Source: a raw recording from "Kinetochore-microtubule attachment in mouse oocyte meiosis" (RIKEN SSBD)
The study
The authors ask how the stability of kinetochore-microtubule attachments is regulated in space and time during meiosis I in mouse oocytes, considering Aurora B/C kinases and the phosphatase PP2A-B56.

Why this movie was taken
It is one recording of a set comparing oocytes that express different green fusions, and was not selected for what it shows. The caption lists mNeonGreen-Nsl1, PP2A-B56ε-mNeonGreen or PP2A-B56ε-mNeonGreen-Nsl1; the file name gives only the first and third. Which one this oocyte had is not recorded. Nsl1 is a kinetochore protein; B56ε is a PP2A regulatory subunit. Left panel: confocal fluorescence, maximum projection of 17 planes 1.5 µm apart; green is the fusion, magenta is H2B-mCherry (chromosomes). Right panel: transmitted light, middle plane only, so the panels do not cover the same depth. Field 30 µm, 0.068 µm per pixel. 60 frames, about 15.1 min apart, 0 to 891.3 min; stage at the first frame and any treatment time are not recorded. Whole-field jumps are probably microscope re-centring. Images are smoothed, gamma 0.8, fixed contrast per channel, bleaching uncorrected. Depth is lost in the projection, and fast events fall between frames.

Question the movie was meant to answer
In an oocyte expressing one of these fusions, where is the green signal relative to the chromosomes, and how do the chromosomes behave over time?

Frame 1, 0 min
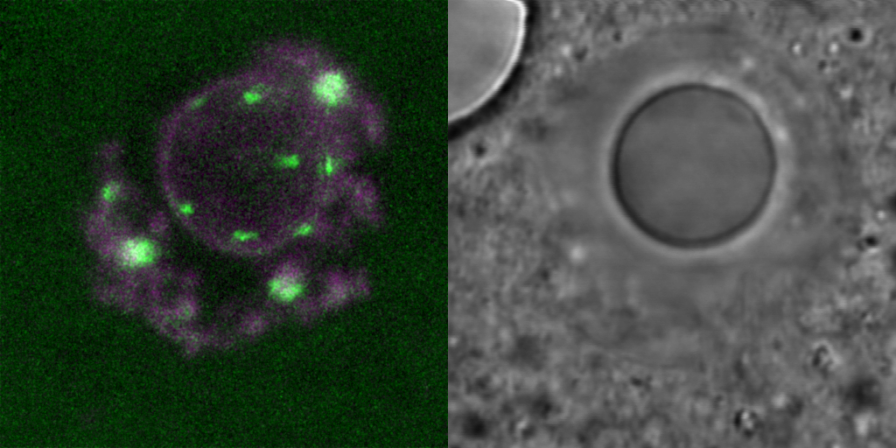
This is a mouse oocyte still in prophase I, before meiotic divisions begin. Its large nucleus, the germinal vesicle, appears as a smooth, granule-free zone around a single round nucleolus about 11 µm across. A diffuse fusion-channel haze fills the cytoplasm but is weaker within the nucleus, consistent with an intact nuclear envelope, although autofluorescence may contribute.

H2B-mCherry shows decondensed chromatin forming a thin rim around the nucleolus, with much of it still spread in patches away from it. That lies between the non-surrounded and surrounded-nucleolus arrangements, as in oocytes completing growth. The fusion is concentrated in small foci, mostly along the nucleolar rim, and in three larger bodies rich in H2B. These are probably centromeres, with the large bodies being chromocentres where several cluster. About ten sites for the 40 pairs of sister centromeres in 20 bivalents implies clustering, though projection also merges them. Kinetochore targeting through Nsl1 would explain the pattern, but it does not identify the fusion.

Once the envelope breaks down, 20 bivalents normally condense, a spindle assembles around them, and kinetochores gradually gain stable microtubule attachments before homologues separate. Aurora B/C destabilises attachments and PP2A-B56 opposes it; tethering B56ε to Nsl1 would test whether added phosphatase stabilises them early. No bivalents or spindle are evident yet.

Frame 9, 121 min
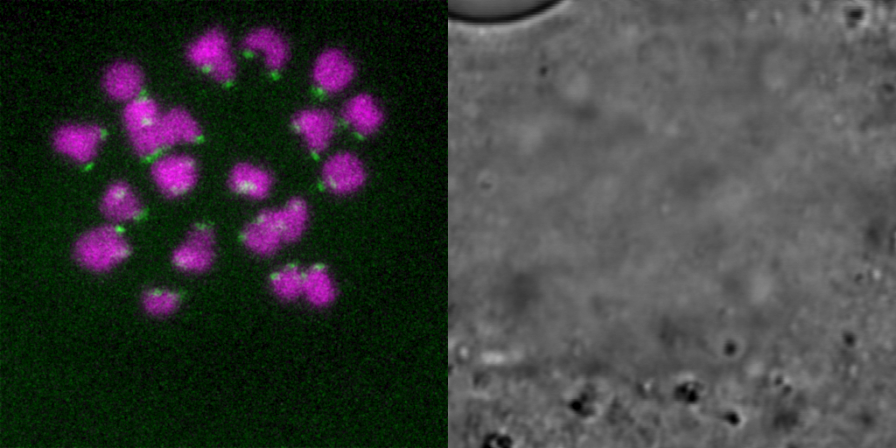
The oocyte has resumed meiosis and entered prometaphase I. Between 15 and 30 min the germinal vesicle broke down: the diffuse fusion, excluded from the nucleus until then, filled it at 30 min, when the nucleolus had lost its sharp outline and survived only as a shrunken H2B shell. By 45 min that shell was gone and the chromatin had condensed into a tangled mass, probably driven by CDK1 activation. By 76 min that mass had largely resolved into separate compact bodies, which changed little in arrangement from 106 to 121 min. About 18 are now distinguishable, near the 20 bivalents expected given overlap, dispersed over roughly 20 µm.

The fusion's large clusters have broken into small foci at bivalent edges, as expected for individual kinetochores. Many outer bivalents turn these foci inward and their arms outward; one is arched, with a focus near each tip. In other mouse oocyte studies, bivalents spread over a microtubule ball in this way before aligning. The granule-poor cytoplasm around them fits a forming spindle, but microtubules are unlabelled and stable bi-orientation cannot be inferred.

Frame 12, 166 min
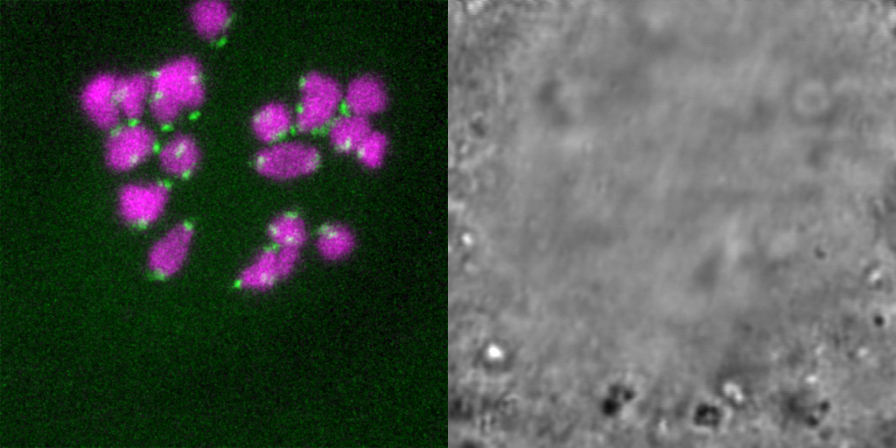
The oocyte is still in prometaphase I, roughly two hours or more after envelope breakdown, but its bivalents have started to move. They kept nearly the same arrangement until 136 min. By 151 min many had regrouped, and by 166 min most sit in clusters on either side of a chromatin-poor corridor, with one bivalent apart at the field edge. Motor forces and growing microtubules probably drive this. In other mouse oocyte work, bivalents gather into a belt around the forming spindle before aligning. A tilted view of one could look like this, but the projection and unlabelled spindle leave that unproven.

Two bivalents are now stretched to about 4 µm, with a focus at each end, suggesting that their homologous kinetochores are pulled apart. Their long axes point in quite different directions, and many other foci still face inward or lie side by side, so the bivalents share no axis and form no metaphase plate. Faint parallel streaks now run through the granule-poor cytoplasm between and around them, where none had a common direction at 121 min; they are probably spindle fibres, so the microtubules may be gaining an axis before the bivalents follow it. Several foci stand slightly off the chromatin, consistent with poleward tension. They look brighter too, but H2B and transmitted light brightened in the same frame, so that is not fusion loading.

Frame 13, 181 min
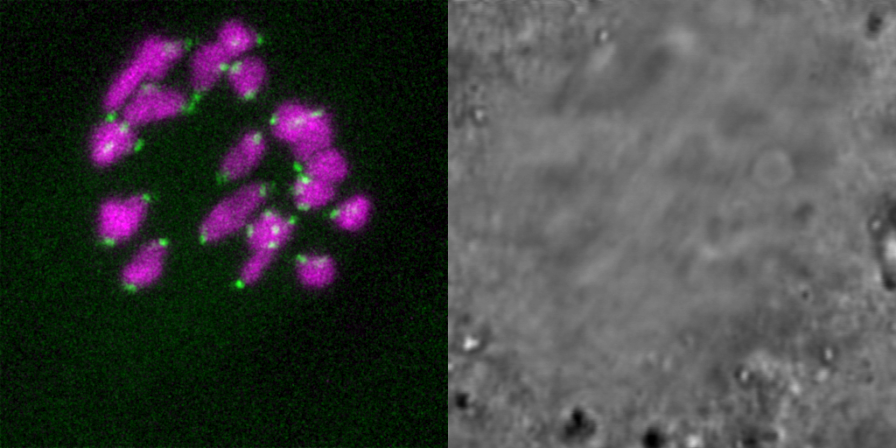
The oocyte is still in prometaphase I, but its bivalents are beginning to share an axis, which suggests that the spindle is becoming bipolar. At 166 min the stretched bivalents pointed in different directions; now about six elongated ones lie roughly parallel, several with a fusion focus at each tip. The longest spans about 5 µm between its foci, up from roughly 4 µm, so opposing pull on homologous kinetochores, resisted by the chiasmata, has probably increased. Faint parallel streaks in the granule-poor cytoplasm run in a similar direction and could be spindle fibres, though microtubules remain unlabelled.

Progress is uneven. Several bivalents toward one side remain compact, with foci beside each other or on one face, so they may not be bi-oriented, or may be seen end-on. The group still surrounds a chromatin-poor region and has not gathered into a plate. Stretching shows tension, not necessarily stable or correct attachment, and individual bivalents cannot all be traced across this interval.

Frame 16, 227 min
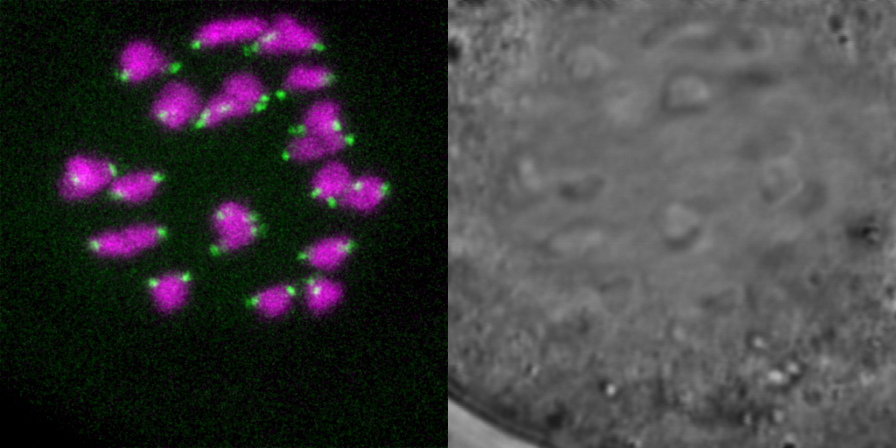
The oocyte remains in prometaphase I, but more of its bivalents now share one axis, so the bipolar pull suggested at 181 min has probably spread. About six lay roughly parallel then; by 227 min most elongated bivalents do, often with a fusion focus at each tip. The longest still span about 4.5 to 5 µm between foci, so stretch has not clearly increased.

The shared axis turned by roughly 35 to 40° over successive frames, suggesting rotation of the spindle or the whole oocyte; the cell edge entering the field cannot separate these, as re-centring could also reveal it.

The bivalents are also spread around the chromatin-poor centre, over about 20 µm, including along that axis. Orientation is therefore running ahead of congression, and no plate has formed. A broad spindle carrying bivalents around its surface would fit. Several compact bivalents still hold both foci on one face, so biorientation looks incomplete, though tilt in depth could mimic this.

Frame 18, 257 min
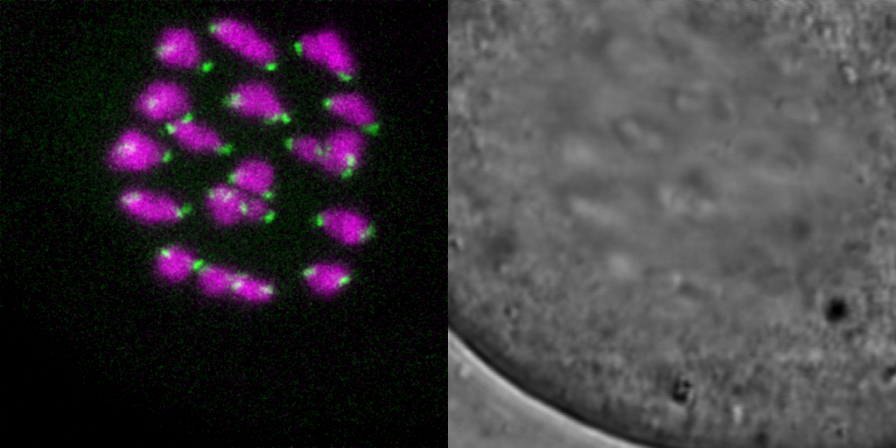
The oocyte is still in prometaphase I, with bipolar tension apparently reaching more bivalents while alignment lags. By 257 min most bivalents, including several rounded ones, carry fusion foci toward opposite sides along the common axis. Some that looked compact may therefore be bi-oriented but tilted in depth. The widest separation between foci remains about 4.5 to 5 µm, so tension has not clearly risen.

The bivalents have also drawn closer along that axis. One lay well apart at 242 min, but by 257 min none did, and their spread fell from roughly 23 to 18 µm. They now also occupy the formerly chromatin-poor centre, though a three-dimensional turn could contribute to both changes. They remain scattered in both directions, without a plate.

Their shared axis held fairly steady until 242 min, then turned by about 30° while staying common to most bivalents. This fits rotation of the spindle or whole oocyte as a unit, rather than attachments breaking and reforming.

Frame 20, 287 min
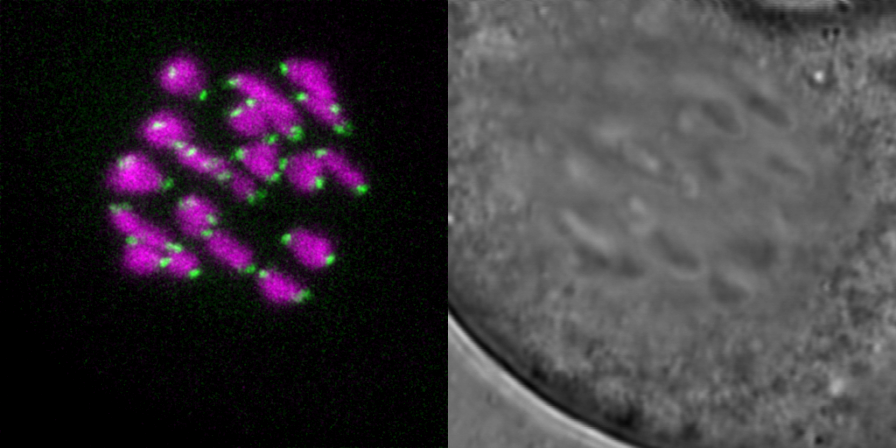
The oocyte is still in prometaphase I, with its bivalents held by opposing pulls but not yet gathered midway between the poles. Most still carry fusion foci at opposite ends, and the broad neighbourhood arrangement held until 272 min. By 287 min the common axis had turned by another 15 to 20°, and some bivalents had slid into new overlaps, so rotation of the spindle or oocyte probably combined with movement within it.

Several bivalents now lie nearly end to end in files along that axis. They therefore sit at different distances from each presumed pole; their spread along it is still about 17 µm, so congression is weak. The widest clear separation between foci is about 5 to 5.5 µm, at most a slight increase in stretch. Three rounded bivalents on one flank keep one focus over the chromatin and another beyond the opposite edge, fitting biorientation tilted in depth.

Elongated bodies in transmitted light coincide with bivalents. The finer streaks at 181 min differ: they ran between and beyond the bivalents, so spindle fibres remain their likelier source. The diffuse fusion signal, plain at 121 min, has sunk almost to the display floor while foci and H2B kept their brightness. The soluble pool has probably shrunk, through kinetochore loading, degradation or bleaching, which the movie cannot separate.

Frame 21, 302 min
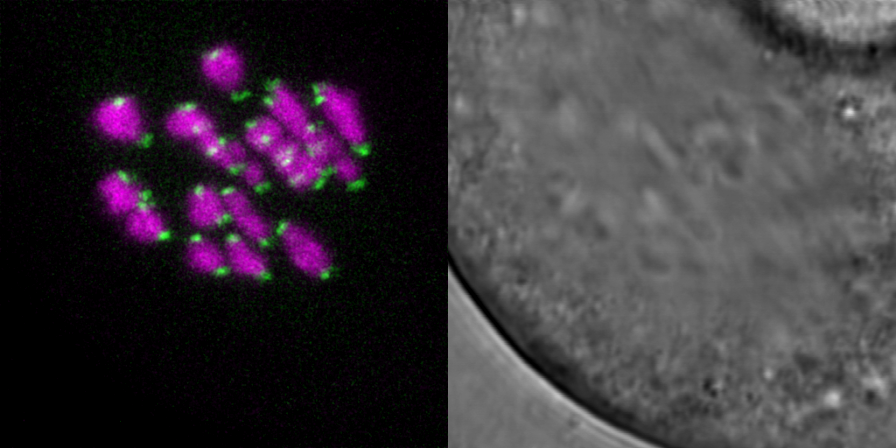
The oocyte is still in prometaphase I; its bivalents have turned together by roughly another 10 to 15° while remaining under bipolar pull. Two rounded flank bivalents, which turned somewhat more, and several elongated ones shifted in the same rotational sense, and fusion foci still mark opposite ends along the new shared axis. Attachments were therefore probably carried along by rotation of the spindle or oocyte rather than remade; the oocyte's rounded edge does not distinguish these.

Some bivalents also moved relative to their neighbours. The end-to-end files are partly broken up, and several bivalents near the cell edge now lie more side by side, as expected if bivalents slide along the spindle, though a turn in depth could contribute. Congression has not clearly advanced: the spread along the axis remains about 17 to 18 µm, with no plate. The widest clear separation between foci is still near 5 µm, giving no evidence of rising tension.

Some end foci appear broadened or doubled across the axis, possibly side-by-side sister kinetochores, but overlapping bivalents could produce the same appearance.

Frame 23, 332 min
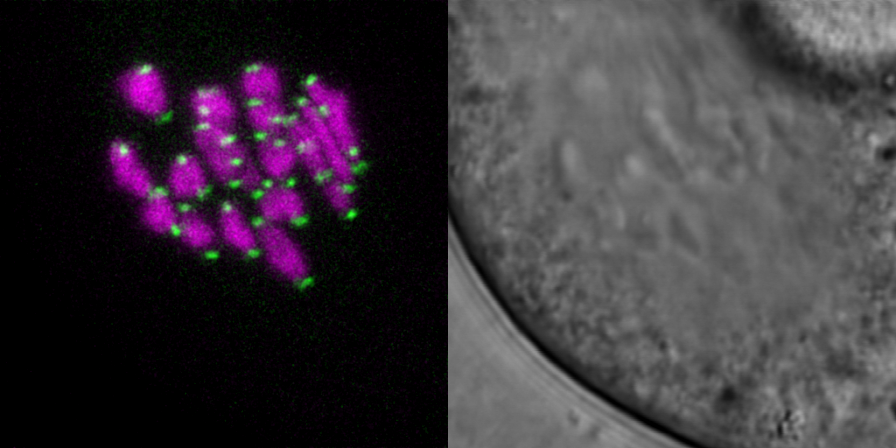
The oocyte remains in prometaphase I, roughly five hours after envelope breakdown, with its bivalents under bipolar pull but still without a plate. Their shared axis turned by about 10 to 15° by 317 min, and the flank bivalents kept their neighbours, so the assembly probably moved largely as a unit. By 332 min central bivalents pointed slightly differently from some outer ones, which could reflect local adjustment or tilt in depth.

Bivalents also moved within the group. A rounded bivalent that stood apart at 302 min now adjoins the central ones, and several slender bivalents lie side by side along one flank. The group still extends about 17 µm along the axis, however, and clear stretch remains near 5 µm, so neither congression nor tension has clearly advanced.

Several fusion foci form short bars across the axis, even on less crowded bivalents, strengthening the side-by-side sister-kinetochore reading. In transmitted light, streaks continue beyond the chromosomes at one end; these could be spindle fibres.

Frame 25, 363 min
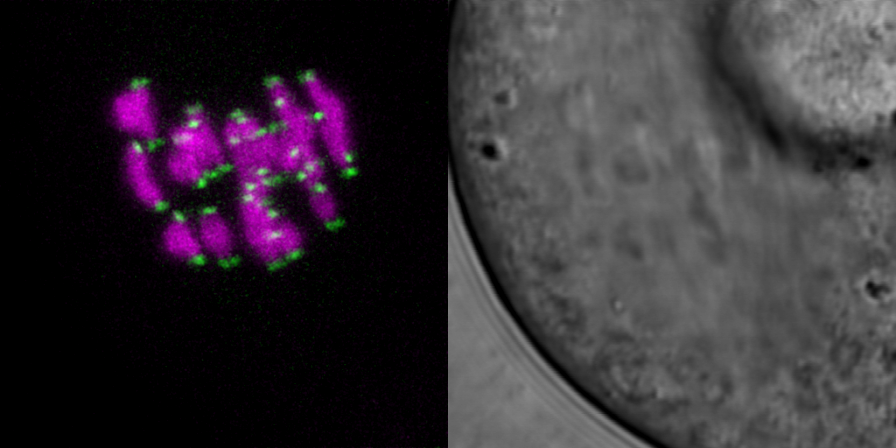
The oocyte is still in prometaphase I, but its bivalents have moved into closer register along the spindle axis. At 332 min they were staggered. By 347 min many had drawn side by side into two rough tiers, with fusion foci forming bands across the axis, and this broadly persisted to 363 min, although central bivalents bridge the tiers. The bivalent protruding farthest toward one end had joined a tier by 347 min. The group now spans about 13 to 14 µm along the axis, down from about 17 µm, most of it lost in the single interval to 347 min. That is real but partial congression, although a shared turn and tilt in depth could contribute.

Two tiers are not a metaphase plate: probably one set of bivalents remains nearer each presumed pole. Most still appear to be under bipolar pull. Two foci on one flank lie about 6 µm apart, but overlapping bivalents make their pairing uncertain, so rising tension cannot be inferred. Poor alignment at this stage could reflect prematurely stabilised attachments, but the unknown fusion and lack of a control leave that untested.

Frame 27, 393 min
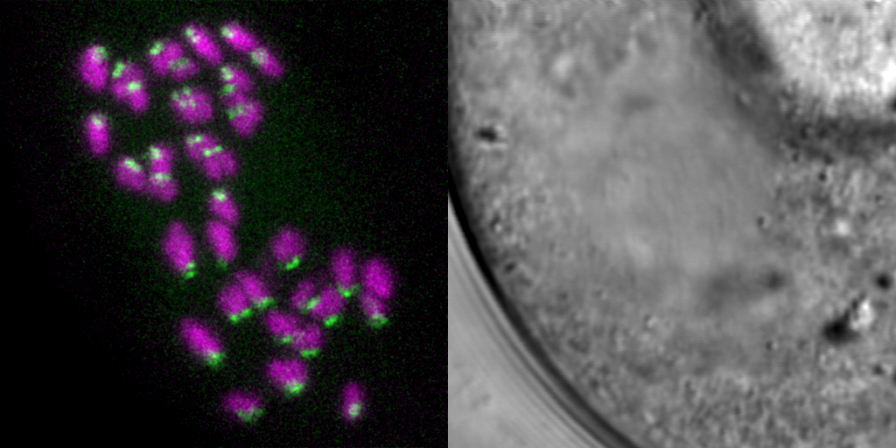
The oocyte has entered anaphase I without ever forming a metaphase plate in the sampled frames. At 378 min its bivalents still stretched between opposite foci, with the two tiers loosened and the group back to about 16 µm along the axis, so its partial congression had been lost again. By 393 min homologues had parted into two sets spanning roughly 30 µm end to end, about 16 to 18 bodies distinguishable in each. Kinetochore foci lead toward opposite poles, with arms trailing.

Presumably APC/C activated separase, which cleaved arm cohesin and released the chiasmata. Many chromosomes carry two adjacent foci, as expected if sisters stay joined at protected centromeres.

Each set is still scattered over about 12 to 15 µm, probably because bivalents split from staggered positions. Two bodies lie end to end midway, with foci facing apart: perhaps homologues that parted late or remain linked. Onset about six hours after envelope breakdown suggests the spindle checkpoint did not require alignment, in line with other mouse oocytes, where meiosis I proceeds despite misaligned bivalents [PMC3898714]; early silencing by tethered PP2A remains speculative. Diffuse fusion signal rose slightly among the separating sets while the foci stayed as bright as before, so it need not come from kinetochores.

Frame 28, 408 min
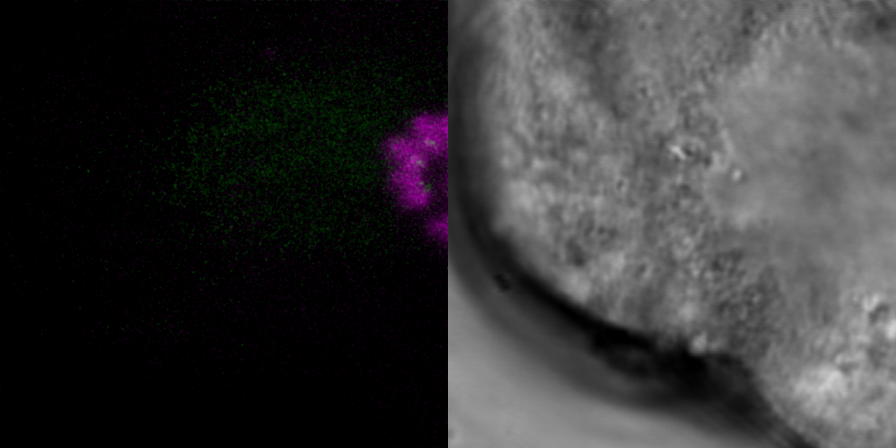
The oocyte is probably in late anaphase or telophase I, with its separated chromosomes gathering into compact groups. The field has shifted, so only part of one mass is in view and neither poleward travel nor partition into a polar body can be followed. At 393 min chromosomes were mostly distinguishable within scattered sets. By 408 min the visible ones have merged into a curved mass about 6 µm tall, with one body just apart, so the set has probably converged toward a spindle pole, although an end-on view could exaggerate this.

The remaining fusion foci are few and faint, on or near the mass's concave side. They have dimmed more than H2B, consistent with release from kinetochores as attachments are dismantled, but greater depth may contribute. A diffuse fusion haze about 15 µm long lies beside the mass; it could mark spindle territory, though microtubules are unlabelled.

The cell outline bends near the mass, but no cleavage furrow or polar body can be confirmed.

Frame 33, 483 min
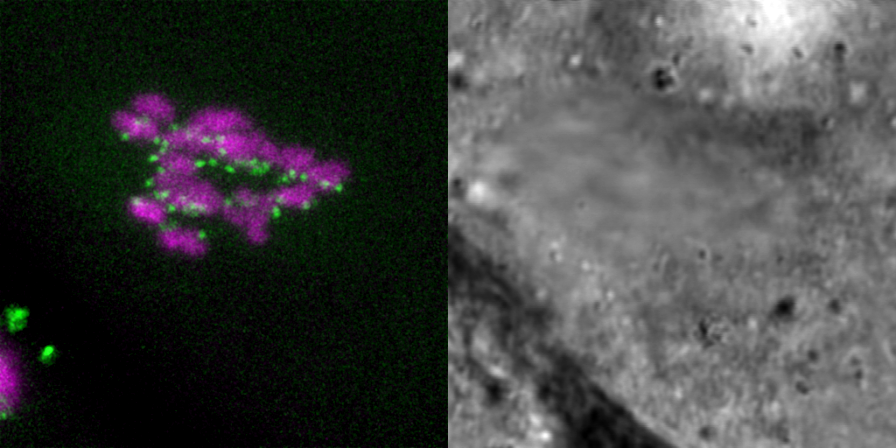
The oocyte has passed from the first division straight into prometaphase II, without visibly rebuilding a nucleus. From 423 to 453 min the retained chromosomes stayed a dense, curved mass about 9 µm long. It began to open at 468 min and by 483 min had spread over about 16 by 11 µm. In other mouse oocytes this interkinesis lasts about 40 min, with only partial decondensation, before chromosomes individualise [PMC6680117]; persistent CDK1 activity is thought to prevent DNA replication while a second spindle assembles.

The fusion's foci recovered from 438 min onward and now lie mostly toward the group's interior, with arms outward, much as in prometaphase I. Kinetochores may be reloading the fusion, but H2B brightened by over a third between 423 and 453 min, so better focus, reduced depth or compaction may contribute. The diffuse signal also rose, from 468 min. There is no metaphase II plate.

A second H2B body, first in view at 423 min, lies beyond the oocyte's edge, probably the other homologue set in a first polar body, although its extrusion was not captured. The bright fusion aggregates near it are unexplained and need not be kinetochores.

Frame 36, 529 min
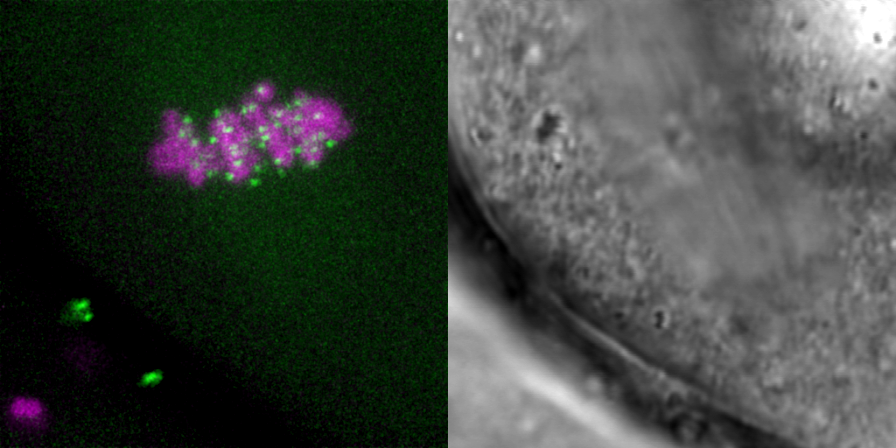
The oocyte has aligned its retained chromosomes into what is probably a metaphase II plate. At 499 min they were still scattered over about 16 by 13 µm, with two standing apart. By 514 min the outliers had drawn in, and by 529 min all visible chromosomes formed a band about 14 µm long and 5 to 6 µm thick. A turn bringing the plate edge-on could exaggerate the final tightening, but fine streaks cross the band roughly at right angles in a granule-poor zone reaching both sides, as expected of a bipolar spindle.

The fusion's foci now lie through the band and on both faces, many close together along the spindle axis. These are probably sister kinetochores pulled toward opposite poles and resisted by centromeric cohesin, although individual pairs cannot be traced. Alignment here, absent in meiosis I, shows this oocyte can congress chromosomes despite expressing the fusion. No anaphase II is visible; oocytes normally arrest at metaphase II until fertilisation.

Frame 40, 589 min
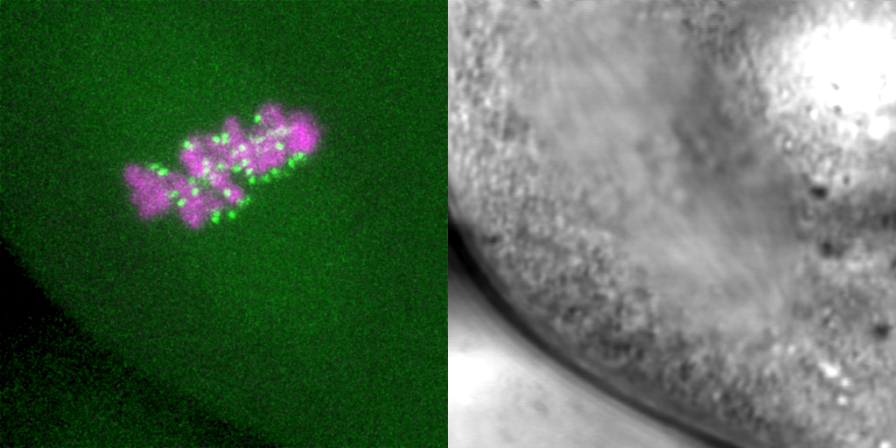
The oocyte is holding a stable metaphase II plate, as expected of an egg arrested until fertilisation. For an hour all visible chromosomes stayed in one band, still about 14 µm long and roughly 5 µm thick, with no lasting outliers. Gaps that opened within it at 559 min had closed by 574 min, and its tilt varied modestly, so small chromosome movements or turns of the spindle probably occurred within a maintained plate.

By 589 min many fusion foci form a row along one face, with others opposite or within the band. This strengthens the case for sister kinetochores facing opposite poles, although pairs remain uncertain. Fibrous streaks cross the plate on both sides, supporting a persistent bipolar spindle. Sisters have not separated; in other oocytes, Emi2 holds APC/C inactive.

The polar-body chromatin shifted about 7 µm relative to the plate by 544 min, then left view. A fusion aggregate beside it shifted less than 3 µm, so the chromatin probably moved within the polar body, or another part of it came into view; rotation of the oocyte alone does not explain it. The final abrupt brightening includes H2B and transmitted light, so it is an imaging change and not more fusion protein.

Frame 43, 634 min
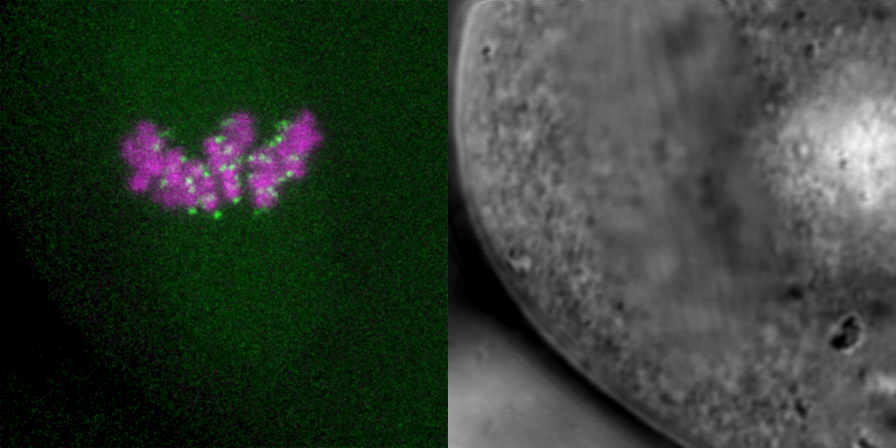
The oocyte is still arrested in metaphase II, but its plate has become less even. Chromosomes held a straight band until 604 min. By 619 min notches separated it into three lobes, and by 634 min it was a shallow crescent whose ends, and one central lobe, project toward the same pole. It remains about 13 to 14 µm across, but spans nearly 7 µm along the spindle axis. Some chromosomes probably slid a few micrometres along the spindle, though a ring-like plate tilted in depth could look similar.

The plate and the fibrous streaks crossing it turned together by about 20 to 25°, and the streaks still run roughly parallel to the nearest cortex, suggesting that the whole oocyte turned or the spindle moved within it. Fusion foci persist on both faces and within the band, and sisters have not separated into two sets, so attachments appear maintained. The brightening at 589 min had largely reversed by 604 min in fusion, H2B and transmitted light alike, so it was not a change in fusion protein.

